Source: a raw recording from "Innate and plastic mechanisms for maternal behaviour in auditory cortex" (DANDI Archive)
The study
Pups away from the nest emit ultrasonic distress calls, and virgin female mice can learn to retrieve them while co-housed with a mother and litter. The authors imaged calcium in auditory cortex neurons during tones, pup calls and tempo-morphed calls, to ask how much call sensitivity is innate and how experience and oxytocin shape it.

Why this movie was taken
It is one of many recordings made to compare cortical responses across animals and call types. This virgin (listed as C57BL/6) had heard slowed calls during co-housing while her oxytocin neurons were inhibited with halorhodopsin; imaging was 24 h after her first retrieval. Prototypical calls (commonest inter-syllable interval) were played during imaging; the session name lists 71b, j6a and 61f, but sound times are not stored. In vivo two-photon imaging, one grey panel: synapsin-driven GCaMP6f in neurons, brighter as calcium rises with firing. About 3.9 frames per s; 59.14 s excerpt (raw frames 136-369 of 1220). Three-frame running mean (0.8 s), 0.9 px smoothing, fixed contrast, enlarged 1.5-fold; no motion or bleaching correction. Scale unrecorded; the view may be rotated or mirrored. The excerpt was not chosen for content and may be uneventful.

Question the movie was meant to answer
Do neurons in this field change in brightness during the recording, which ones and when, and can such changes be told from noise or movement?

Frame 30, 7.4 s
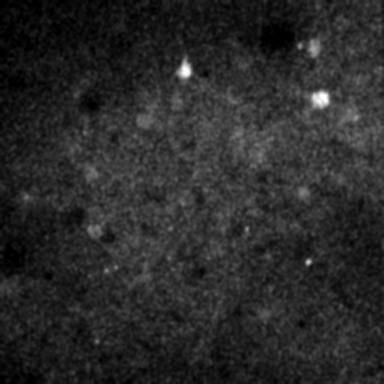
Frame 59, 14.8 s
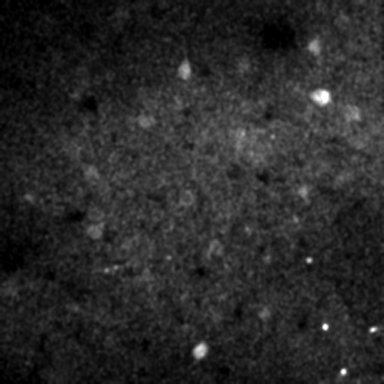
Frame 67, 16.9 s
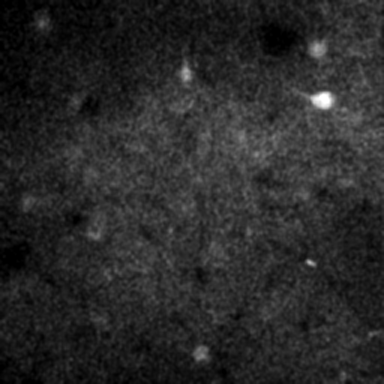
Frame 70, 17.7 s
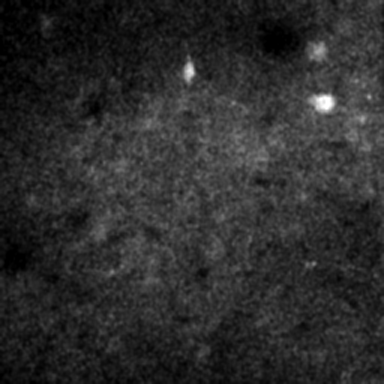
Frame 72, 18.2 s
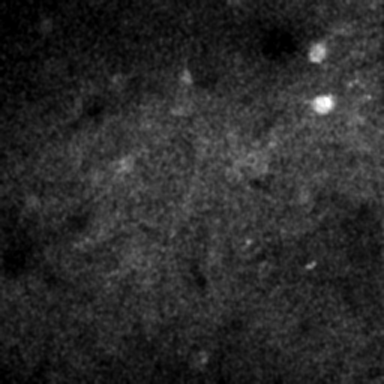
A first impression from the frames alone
The tapering neuron's rises recur about every 10 s, suggesting a hidden trial rhythm or an infraslow state. Seen: this soma rises quickly and then fades slowly, with rises near 6.4-7.2 s, 17.2-19.2 s (confounded by movement), 27.1-27.9 s, 37.6-38.7 s, 47.1-48.1 s and 57.5-58.5 s. The onsets are spaced about 10 s apart, roughly 40 raw frames. The bright, already decaying start at 0 s fits an earlier rise before the excerpt. The notes treated each rise as a separate bout and missed the spacing. Inference: a neuron firing at random would seldom keep this spacing over six rises. A fixed sound interval, a slow cortical or arousal rhythm, or a repeated body movement could each set it. If sounds set it, the stimulus schedule might be recoverable from the fluorescence although it was not stored.

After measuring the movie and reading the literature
One neuron brightens on a 40-frame clock
In one minute of recording, one hearing-cortex neuron's five largest clear brightenings all began at the same point of a 40-frame (10.24 s) cycle, which fits a sound repeated on a fixed timer better than a slow brain rhythm, though the sound times themselves are not stored.

The cause could not be tested directly: sound times are not stored, only 234 of 1220 raw frames were supplied, there is no silent recording, and the source paper would not open. What follows separates what is seen from what is inferred.

Seen: one teardrop-shaped neuron, of 98 regions measured, brightens sharply at raw frames 164, 244, 284, 324 and 364. These are its five largest movement-free rises, and all sit at the same phase of a 40-frame, 10.24 s cycle. Random event times never matched this in 200,000 draws with the period left free. The missing cycle, at 204, also has a rise on the same frames, but it lies in a movement episode; the much larger jump at 19 s is largely refocusing. The cell also has five smaller clean rises off the cycle, and when all ten are counted the alignment is unremarkable with a free period (10% of draws). So the large rises keep time; the cell is not a pure oscillator.

Movement does not account for the five clean rises: image correlation is steady, a bright neighbour does not rise consistently, and the cell's process lights with its soma.

What sets the clock? In a different field of the same mouse, 26 of 74 onsets fall in the phase window defined by this movie, the best of 40 possible windows. A shared phase across separate recordings fits a protocol started with the scanner, not an internal rhythm. A period near 40 frames also appears in the population activity of other3 and other4. Against this, the phase is not shared by the other four movies, other5 prefers 48 frames, other3 fails when single cells are tested, and locked-cell counts beat chance only in other4. Few neurons follow the clock, and support outside this mouse is weak.

The same neuron can be found in the morphed-call movie. It shows no convincing locking there, but movement removes 26% of frames and small bumps remain near the same phase, so no claim of call preference is warranted.

I conclude that an external 40-frame clock, most likely call playback, drove the large rises of this one neuron (about 80% for playback). The first reader's trial-rhythm idea is supported and the infraslow alternative is unlikely, though not excluded. The 3-frame averaging and excerpting could not have produced the period. Clocked, repeated sounds with aligned calcium responses are standard (PMC11538960). The biology is ordinary; what is left is a practical point, that the missing playback interval may be readable from the fluorescence, which the full recording or the paper's Methods would settle.

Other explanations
1) Intrinsic infraslow or arousal rhythm, about 6%. For: a 10 s scale is plausible. Against: onsets keep to one frame over 200 frames; onsets in a separate recording of the same mouse cluster in the same phase window. The lack of clear locking in the morph movie is only weak evidence. 2) Movement or focus artefact for the five clean rises, about 3%. Against: checks (steady correlation, neighbour not rising, process lights with the soma). It does explain the dip and overshoot at 18-19.2 s. 3) Coincidence or choice of rises, about 4%. Against: 0 of 200,000. For: 2089 of 20,000 when all ten rises are used with a free period, and few other cells lock. 4) Another event on the same clock (shutter, speaker or scanner noise), about 7%; this would give the same timing and cannot be excluded without sound records. 5) Sound-evoked or regular unseen body movement: not testable here; no periodic displacement was found.

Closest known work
Nearest opened: PMC11538960, two-photon imaging of mouse auditory cortex at 4 Hz, vocalization stimuli played 10 times each at a fixed 5 s interval, scanner-triggered, traces aligned to sound with the Schiavo et al. criterion. Same: clocked, repeated sounds and sound-aligned calcium rises. Different: young mice, adult male calls, stored triggers, 5 s interval. Left as new: only that a 40-frame clock can be read from fluorescence in this deposited recording whose sound times are missing. Others: PMC13321355 (opened), pup-call responses and maternal experience, no single-cell playback rhythm in passages read; PMC8387235 (opened, a check, no match for the terms); PMC13431271 (opened, a check, references only); PMC11968106 (abstract only), 0.01-0.03 Hz dentate gyrus rhythm in sleep, slower and elsewhere. PMC7677212: not openable.

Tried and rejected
First extraction missed the soma (corrected). First six-movie run timed out. One phase common to all mice: rejected. Population-locking test at the start-of-cycle window: positive only in other6. Vector strength of all onsets at period 40 in main is 0.15 and not the best period (36, 0.18); best periods elsewhere: other2 42, other3 32.5, other4 34.5, other5 30.5, other6 39. Counting locked cells against random times: only other4 passes. Autocorrelation: weak. My earlier statement that the morph movie argues clearly against a pacemaker was narrowed after a check. PROCESSING: a 3-frame running mean and 0.9 px blur cannot create a 40-frame period, and the excerpt's start does not set the phase because phase is counted in raw frames; averaging does round onsets to about one frame. The 232-frame excerpt limits this to six cycles. Block-wise acquisition of 40 frames could set a clock but not selective rises over 3-5 frames. Projection does not apply (single plane), but depth movement does, at 16.5-19.2 s. Not run because data are missing: full-recording interval test, silent control, match to stimulus log.

